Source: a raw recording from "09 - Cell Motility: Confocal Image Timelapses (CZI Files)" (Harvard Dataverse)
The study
Live cells carrying a constitutive red fluorescent reporter were imaged hourly in hydrogels (3D culture inferred) under three conditions: Control, Stiff and CondMed (the last two inferred to mean gel stiffening and conditioned medium). Each had three gels with three fields per gel, imaged in four sessions. Species, cell type and gel composition are not stated.

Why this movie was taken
It is one of many routine recordings made to track cell motility, not chosen for an event. It shows CondMed, gel 3, field 2. Left: red reporter in grey, maximum projection of 27 confocal planes (nominal step 5.67 µm). Right: the same signal in red over brightfield (middle plane only), used to track gel drift. Ten frames, 1 h apart, are labelled hours 15-24; hour 0 and treatment timing and dose are unknown. Each panel shows the same 639 µm field (1.07 µm/pixel). The projection hides depth; the brightest parts saturate. Drift is uncorrected, cells can leave the imaged depth, and brightfield shows objects outside it. Large round outlines are unidentified.

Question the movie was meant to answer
Do the reporter-carrying cells move or change shape over these hours, beyond any motion shared by the whole field?

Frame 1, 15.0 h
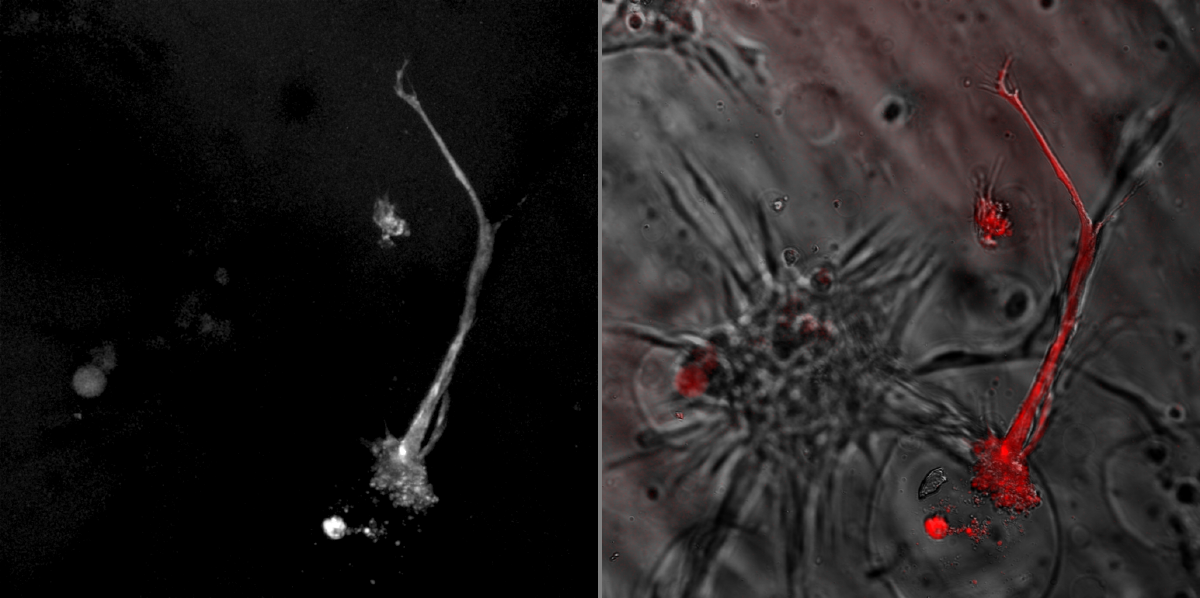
The system is a population of living cells in a hydrogel, probably in 3D, carrying a constitutive red reporter that outlines cell bodies and processes without reporting any signal or treatment response. In other 3D gels, cells move by extending actin-rich protrusions, gripping the matrix and pulling the body forward, often through softened or degraded paths. Conditioned medium, if that is what CondMed means, would bring secreted factors that might alter this behaviour. The recording asks whether these cells move or reshape beyond whole-gel drift.

At 15 h the brightest structure is already highly polarised: a slender strand more than 400 µm long, with a side branch and a fine forked tip that looks like an exploring protrusion. Its length leaves open whether it is one cell or several joined end to end. Its base ends in a granular, lumpy mass, and a compact bright body with scattered fragments lies nearby, probably cell debris or dying cells. A smaller ragged cell or fragment sits apart. Brightfield also shows a large cluster with radiating strands, resembling a multicellular aggregate spreading into the gel; it carries little reporter, so its cells may express it weakly or lie outside the imaged depth. One frame cannot show whether any of these is moving.

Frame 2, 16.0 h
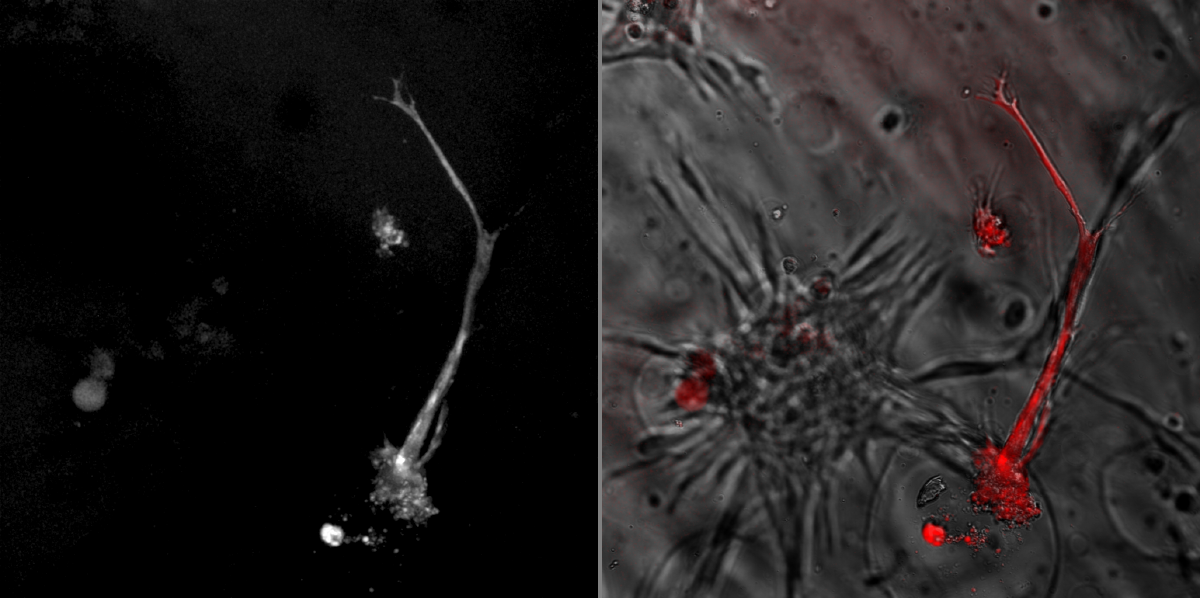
The long strand's tip is reshaping while most of its shaft stays in place. The gel slides about 9-10 µm in one direction, carrying the debris, the ragged fragment and the crystal-like particle together. Beyond that shared shift, the forward prong of the fork shortens by roughly 6-9 µm, while reporter appears along about 20 µm of a sideways prong that carried no detectable reporter at 15 h. Brightfield already outlined a fine sideways process there at 15 h, with a small rounded body just beyond its end. The likeliest reading is therefore cytoplasm filling and thickening an existing process, rather than 20 µm of new growth, while the forward prong loses support; a prong tilting in depth could also look shorter in the projection. The body has not followed: the shaft and base stay within a few micrometres of the drift, so the cell or cells are reshaping more than migrating.

The compact bright body and ragged fragment move only with the gel, which fits inert debris or dying cells but does not prove it. The aggregate keeps its radial strands; its core texture changes, through cell rearrangement or a small focus shift.

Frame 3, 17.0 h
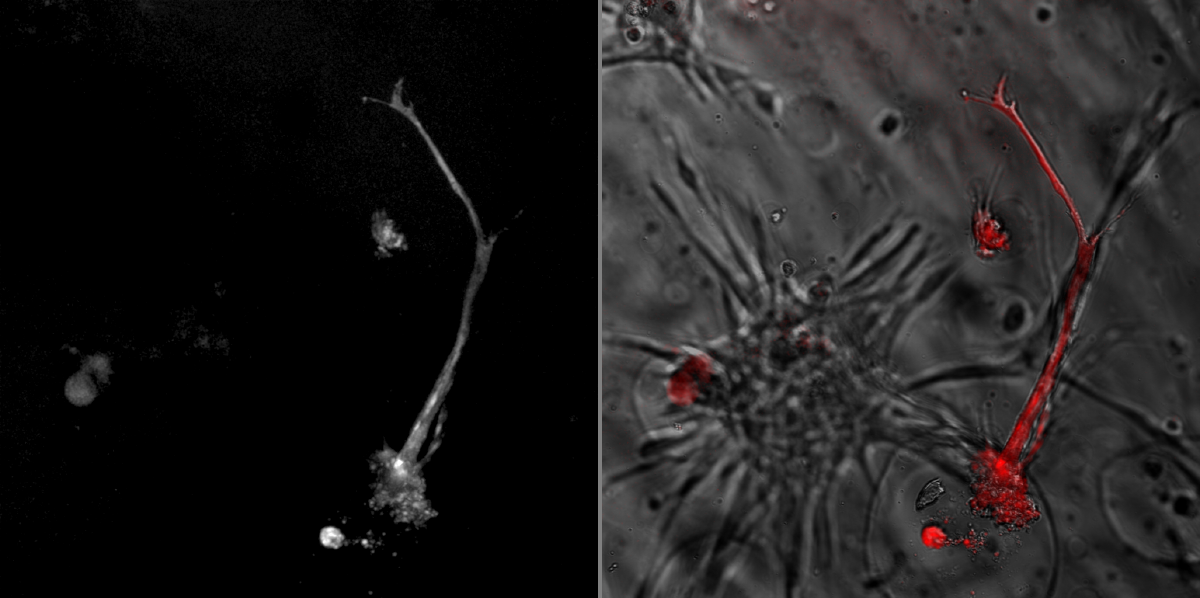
The strand's tip keeps exploring sideways, while its shaft and base show no clear travel beyond the gel's shared slide, now only about 3 µm. Reporter in the sideways prong reaches roughly another 10 µm and now meets a small knob, so the process has probably closed the gap to the rounded body that brightfield already showed here at 15 and 16 h. The knob was therefore not built this hour: it could be an older swelling on a hair-thin extension, or a particle or cell remnant that the prong has contacted. The forward prong holds its length but widens at its root, and a fine spike beside it shortens. Actin assembly probably favours the sideways branch, though it has not yet drawn the body forward.

At the aggregate's edge, a dim rounded cell or cell pair changes too: its larger body shifts about 12 µm, partly against the drift and partly outward, and draws in against its smaller neighbour. Active movement, pulling by adjoining cells, or rolling of a loosely held, perhaps dying cell could each do this.

One of the aggregate's unlabelled strands, facing the ragged fragment, shows its blunt tip about 20 µm farther out, through advance or rise into focus. The ragged fragment still follows the gel with little reshaping.

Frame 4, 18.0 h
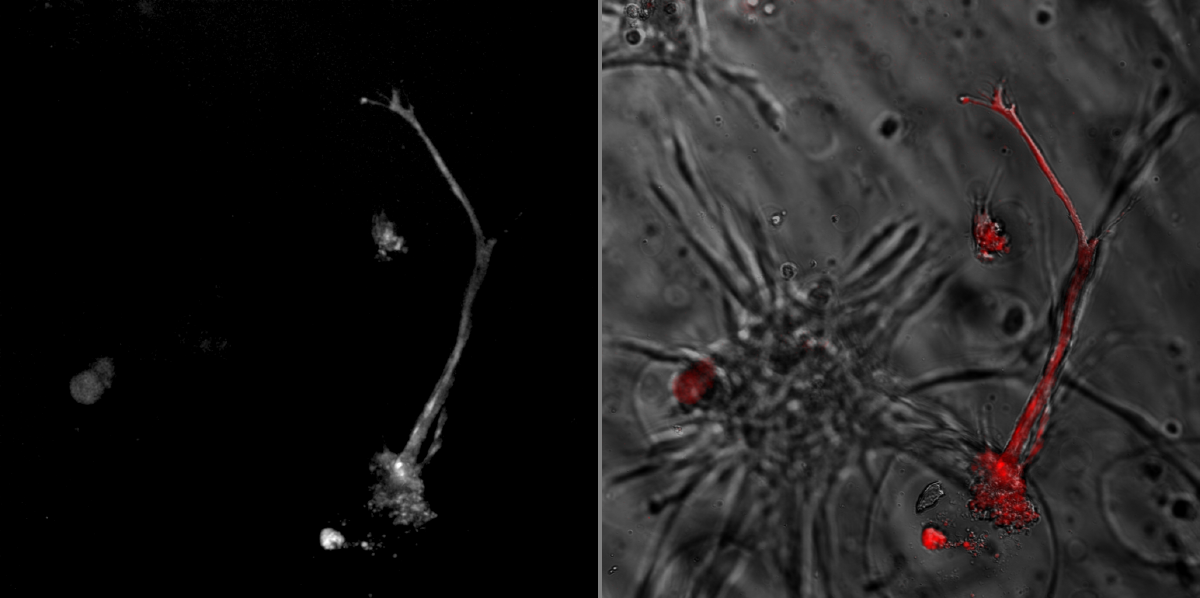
The strand's tip keeps remodelling, and the sideways branch now holds where reporter had been extending. The gel slides only about 2-3 µm, so the forward prong's loss of roughly 8 µm of reporter exceeds the drift. A small isolated spot of reporter stays where the prong's tip had been, and brightfield still shows a faint outline toward it, so the prong has probably thinned to a hair-like remnant rather than withdrawn cleanly; in other cells, retracting edges leave thin fibres that can carry vesicles [PMC9786993]. A fine spike, about 15 µm long, now shows reporter between the forward and sideways prongs. The shaft and base again show no clear independent travel.

The dim pair at the aggregate's edge keeps moving but turns: after last hour's partly outward shift, the larger body moves about 9 µm inward and along the edge, and the two outlines now overlap as one oval. That change of course fits rolling or swinging against the neighbour as well as contraction or pulling by adjoining cells. Overlap in depth could look the same, so fusion is not shown.

Reporter signal has dimmed across living strand and debris together, so it does not report reduced expression.

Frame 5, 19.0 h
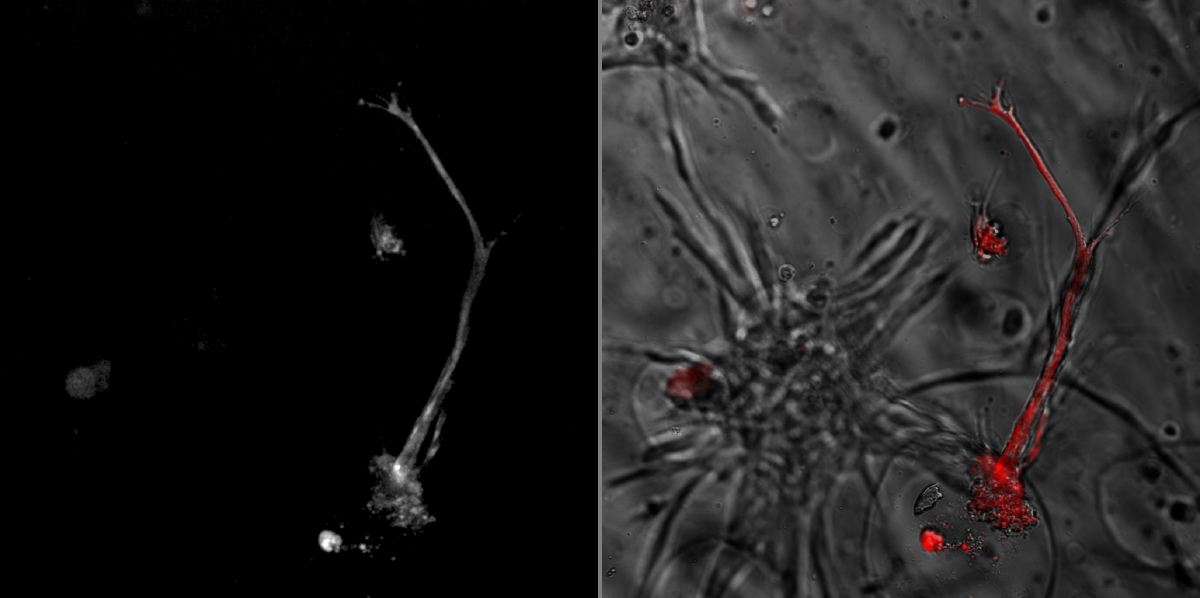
The aggregate is the more active partner this hour. One of its outgoing strands now shows as a dark, continuous process joining the neighbouring cluster, tens of micrometres beyond where it was clear at 18 h. Brightfield covers one plane, so an existing strand coming into focus could look the same. Another strand, facing the ragged fragment, carries its blunt tip roughly 10 µm farther, with a fainter point beyond.

The dim pair at the aggregate's edge changes course again. Beyond a gel slide of about 3 µm, the larger body shifts roughly 8-9 µm, mostly along the aggregate's edge and only slightly outward, while staying nearly round and its neighbour stays nearly still. Swinging around the neighbour, by active contraction or passive turning, fits better than a sustained pull inward.

The red strand's shaft and base again hold. Its sideways prong stays put, so that tip has probably paused. The mid-shaft side branch shows its broken line of reporter again, as it did from 15 to 17 h, and brightfield outlines the same thin branch throughout, so this is renewed visibility of an old process rather than a new protrusion.

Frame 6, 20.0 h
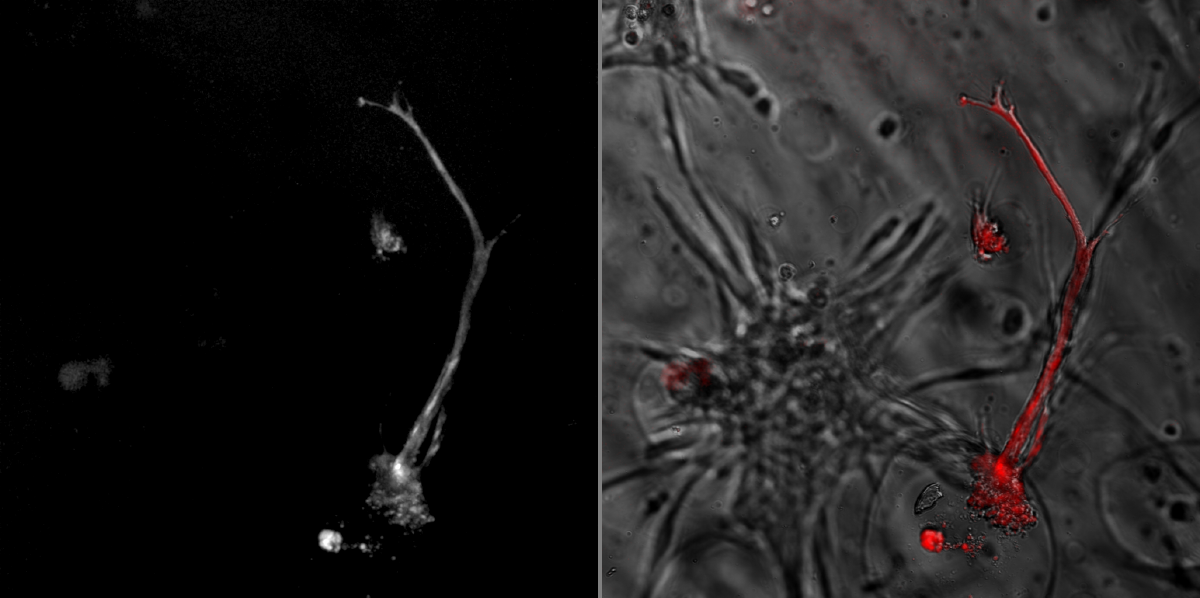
The dim pair at the aggregate's edge is the most active reporter-carrying element this hour, and its two bodies pull apart. The larger one shifts roughly 10 µm outward from the aggregate, and some 6 µm along its edge, while debris and crystal stay within about 1 µm, so gel drift cannot explain it. The smaller body stays close to its place but lengthens, and a narrow bridge of reporter still joins the two. My 18 h merger therefore looks like temporary contact or overlap. Cells that adhere and deform as one moves would fit, as would two lobes of a single cell; cytokinesis would also leave a bridge, but nothing here shows a nucleus.

The red strand's shaft and base hold again. Its sideways prong keeps its knobbed end within a few micrometres, and the mid-shaft side branch persists without clear growth.

The aggregate's long dark process still joins the neighbouring cluster and now looks thicker, so it has lasted beyond a single hour. The strand facing the ragged fragment carries its dark tip about 20 µm farther, over gel marks that stay equally sharp. A second hour of advance in one direction favours cells extending into the gel over a focus change.

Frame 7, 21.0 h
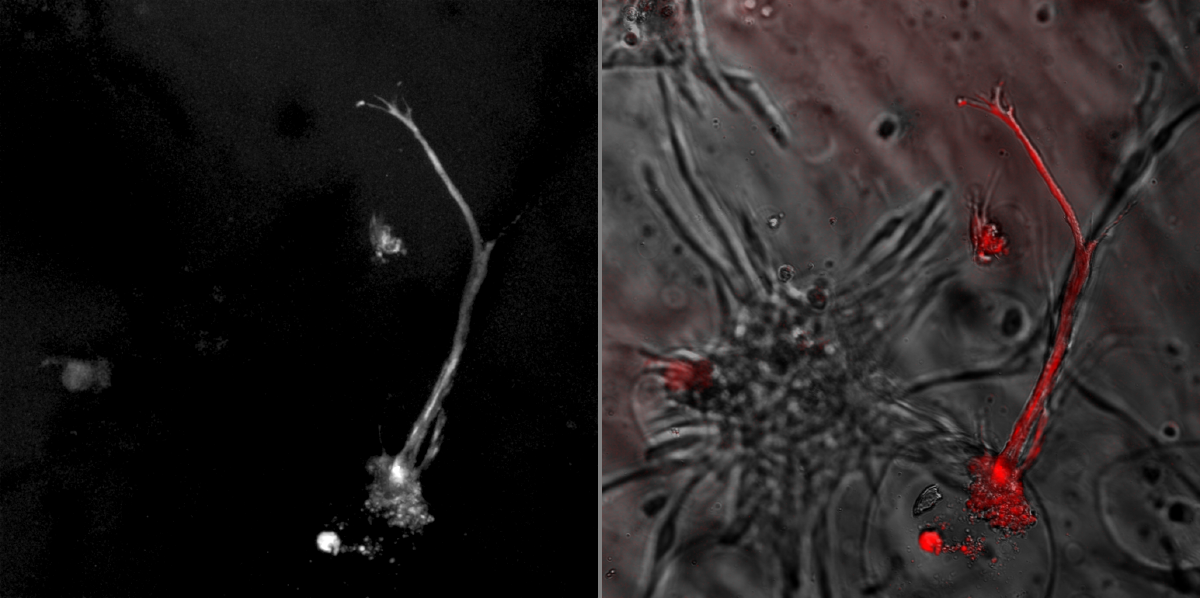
The dim pair at the aggregate's edge now shows a thin reporter-filled process roughly 20-25 µm long, pointing outward from the aggregate beside an older unlabelled strand. Its two bodies close up again, the larger shifting about 6 µm, mostly back inward, while the bright debris stays within 1-3 µm. Protrusion with body contraction fits a living cell, or adhering cells, pulling on the matrix, and makes passive rolling of dying material less likely. The renewed contact also weakens division as the reason for the 20 h separation.

At the red strand's tip, reporter almost disappears from the forward prong although brightfield still outlines it, and although the rest of the strand brightens; cytoplasm has probably drained or thinned there. The fine spike between the prongs, present since 18 h, stands out clearly at much the same length, and the knob stays within about 2 µm. The shaft and base do not move. Diffuse background and all structures, debris included, brighten this hour, so the pair's faint process may have existed earlier, unseen.

The aggregate's strand facing the ragged fragment carries its dark tip nearly 20 µm farther, a third hour in the same direction, and a strand of the neighbouring cluster lengthens too. With gel marks beside them unchanged, advance is now more likely than refocusing.

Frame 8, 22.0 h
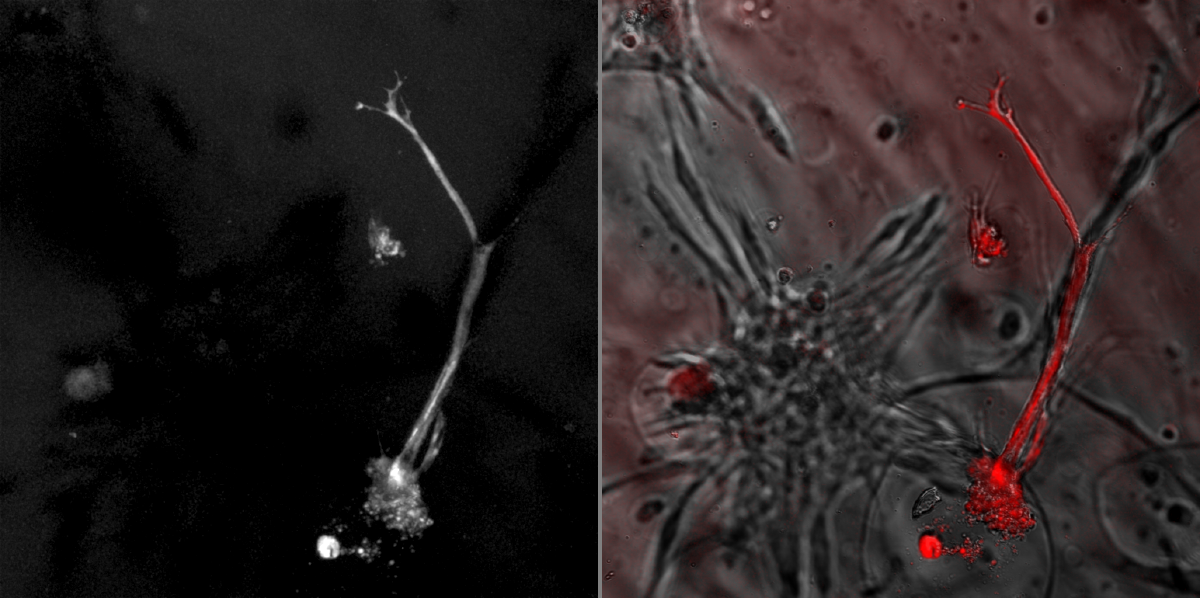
The red strand's tip rebuilds its forward prong. Reporter refills the stub that had nearly emptied at 21 h and continues outward as a thick process with small forks at its end, reaching about 25 µm beyond the stub, along the earlier forward prong's course and past the spot that had marked its tip. Brightfield shows the process standing taller as well, so this is growth and not only brightening. It advances against a gel slide of about 3 µm, while the knobbed sideways prong stays within that slide. Actin assembly probably favours this branch again, with cytoplasm filling it. The shaft and base still do not follow. Where the side branch leaves the shaft, reporter is almost interrupted across the strand, which suggests separate cells meeting end to end or a local constriction.

The dim pair at the aggregate's edge no longer shows its outward process and draws into a compact oval, the larger body shifting about 8 µm. Contraction after a failed grip would fit; so would rounding before division or death. Higher haze could hide a thin remnant.

The aggregate's strand facing the ragged fragment pauses. The neighbouring cluster's strand now ends in a distinct spindle-shaped body, perhaps a leading cell, its tip about 15 µm farther out. The diffuse haze rises in control and stiffened gels over the same hours, so it is not specific to these cells.

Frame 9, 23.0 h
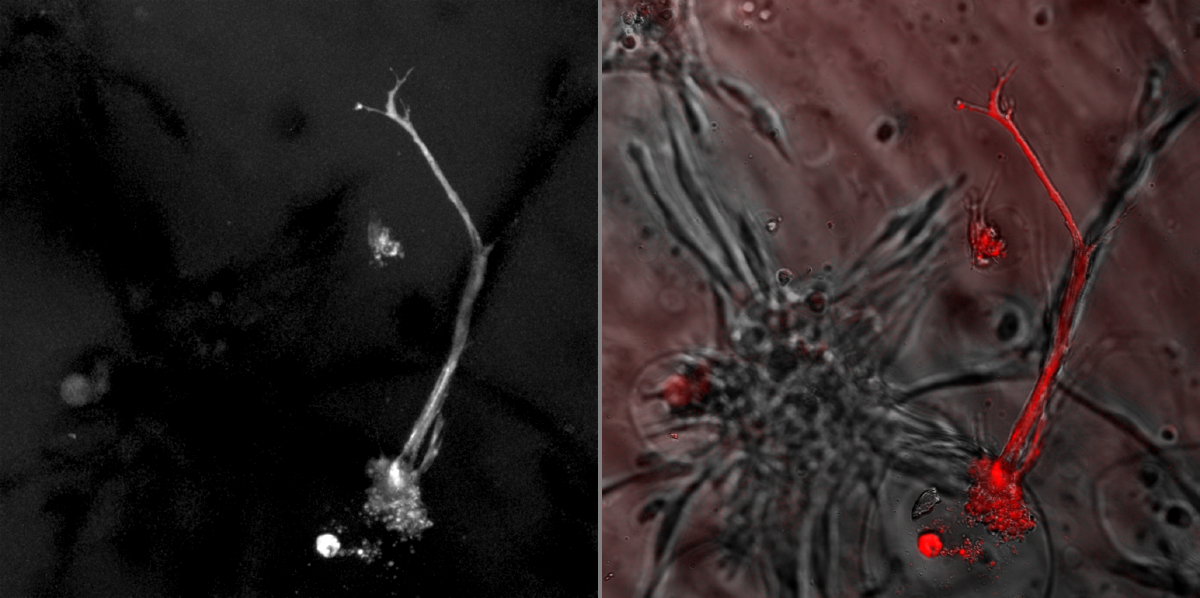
The aggregate pushes its strand facing the ragged fragment forward again: a narrow dark tip now extends some 20-35 µm beyond its former blunt end, over gel marks that stay in place, so after the pause at 22 h the outward advance resumes. The neighbouring cluster's leading body draws its thick part back several micrometres while its front narrows to a point that holds its place, which fits a cell thinning behind an anchored tip.

The dim pair at the aggregate's edge swings apart again after two hours pressed together. The larger body moves about 10 µm, outward and back along the edge, while the bright debris shifts only about 2 µm. It returns to a round shape about 30 µm across, while its neighbour becomes a narrow crescent still touching it. Repeated approach and separation suits adhering cells under alternating contraction and release better than steady migration; rotation of a dim, loosely held pair could look similar. Rounding alone cannot separate relaxation from early death or division, and two bodies were present long before.

The red strand's forward process keeps its sturdy base and splits into fine spikes, one reaching roughly 10 µm farther at an angle. The knobbed prong, shaft and base hold, so exploration still brings no body movement.

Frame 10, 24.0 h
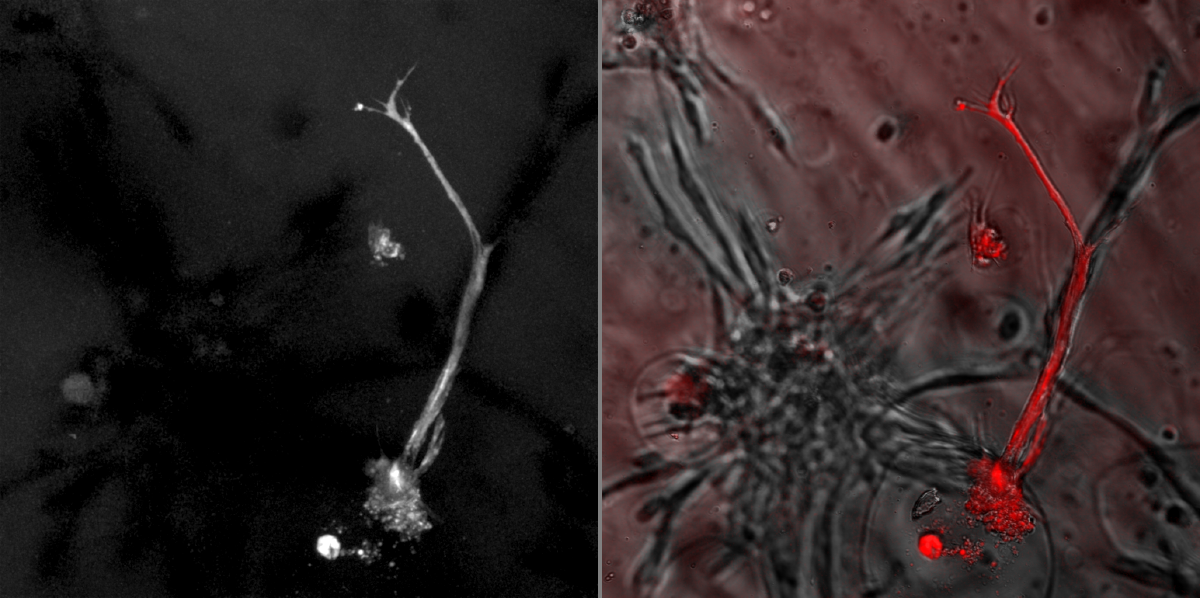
The red strand's tip consolidates on one heading: its forward process keeps a sturdy stem and ends in a single main spike, reaching roughly 5-10 µm farther while the neighbouring fine spikes beside that end shrink or fade. Actin support is probably concentrating in one protrusion. The gel slides less than about 1 µm, and the knobbed prong, shaft and base stay in place, so no body follows. A faint new spike, about 20 µm long, rises from the granular base; if real, at least part of that mass is living cell rather than debris.

The dim pair's larger body stops its swing, holding position but turning from round to slightly angular, while its crescent neighbour breaks into faint patches. Renewed overlap or loss of dim signal could explain this; no division is evident. Faint reporter patches in the aggregate's core, also seen at 15 and 16 h, are visible again as the whole field brightens, so they are probably weakly expressing cells and not new expression.

The aggregate's strand facing the ragged fragment gains about another 10 µm. Over these nine hours, the reporter-carrying strand reshapes without sustained body migration, whereas this unlabelled strand has carried its tip about 90 µm into the gel since 17 h.

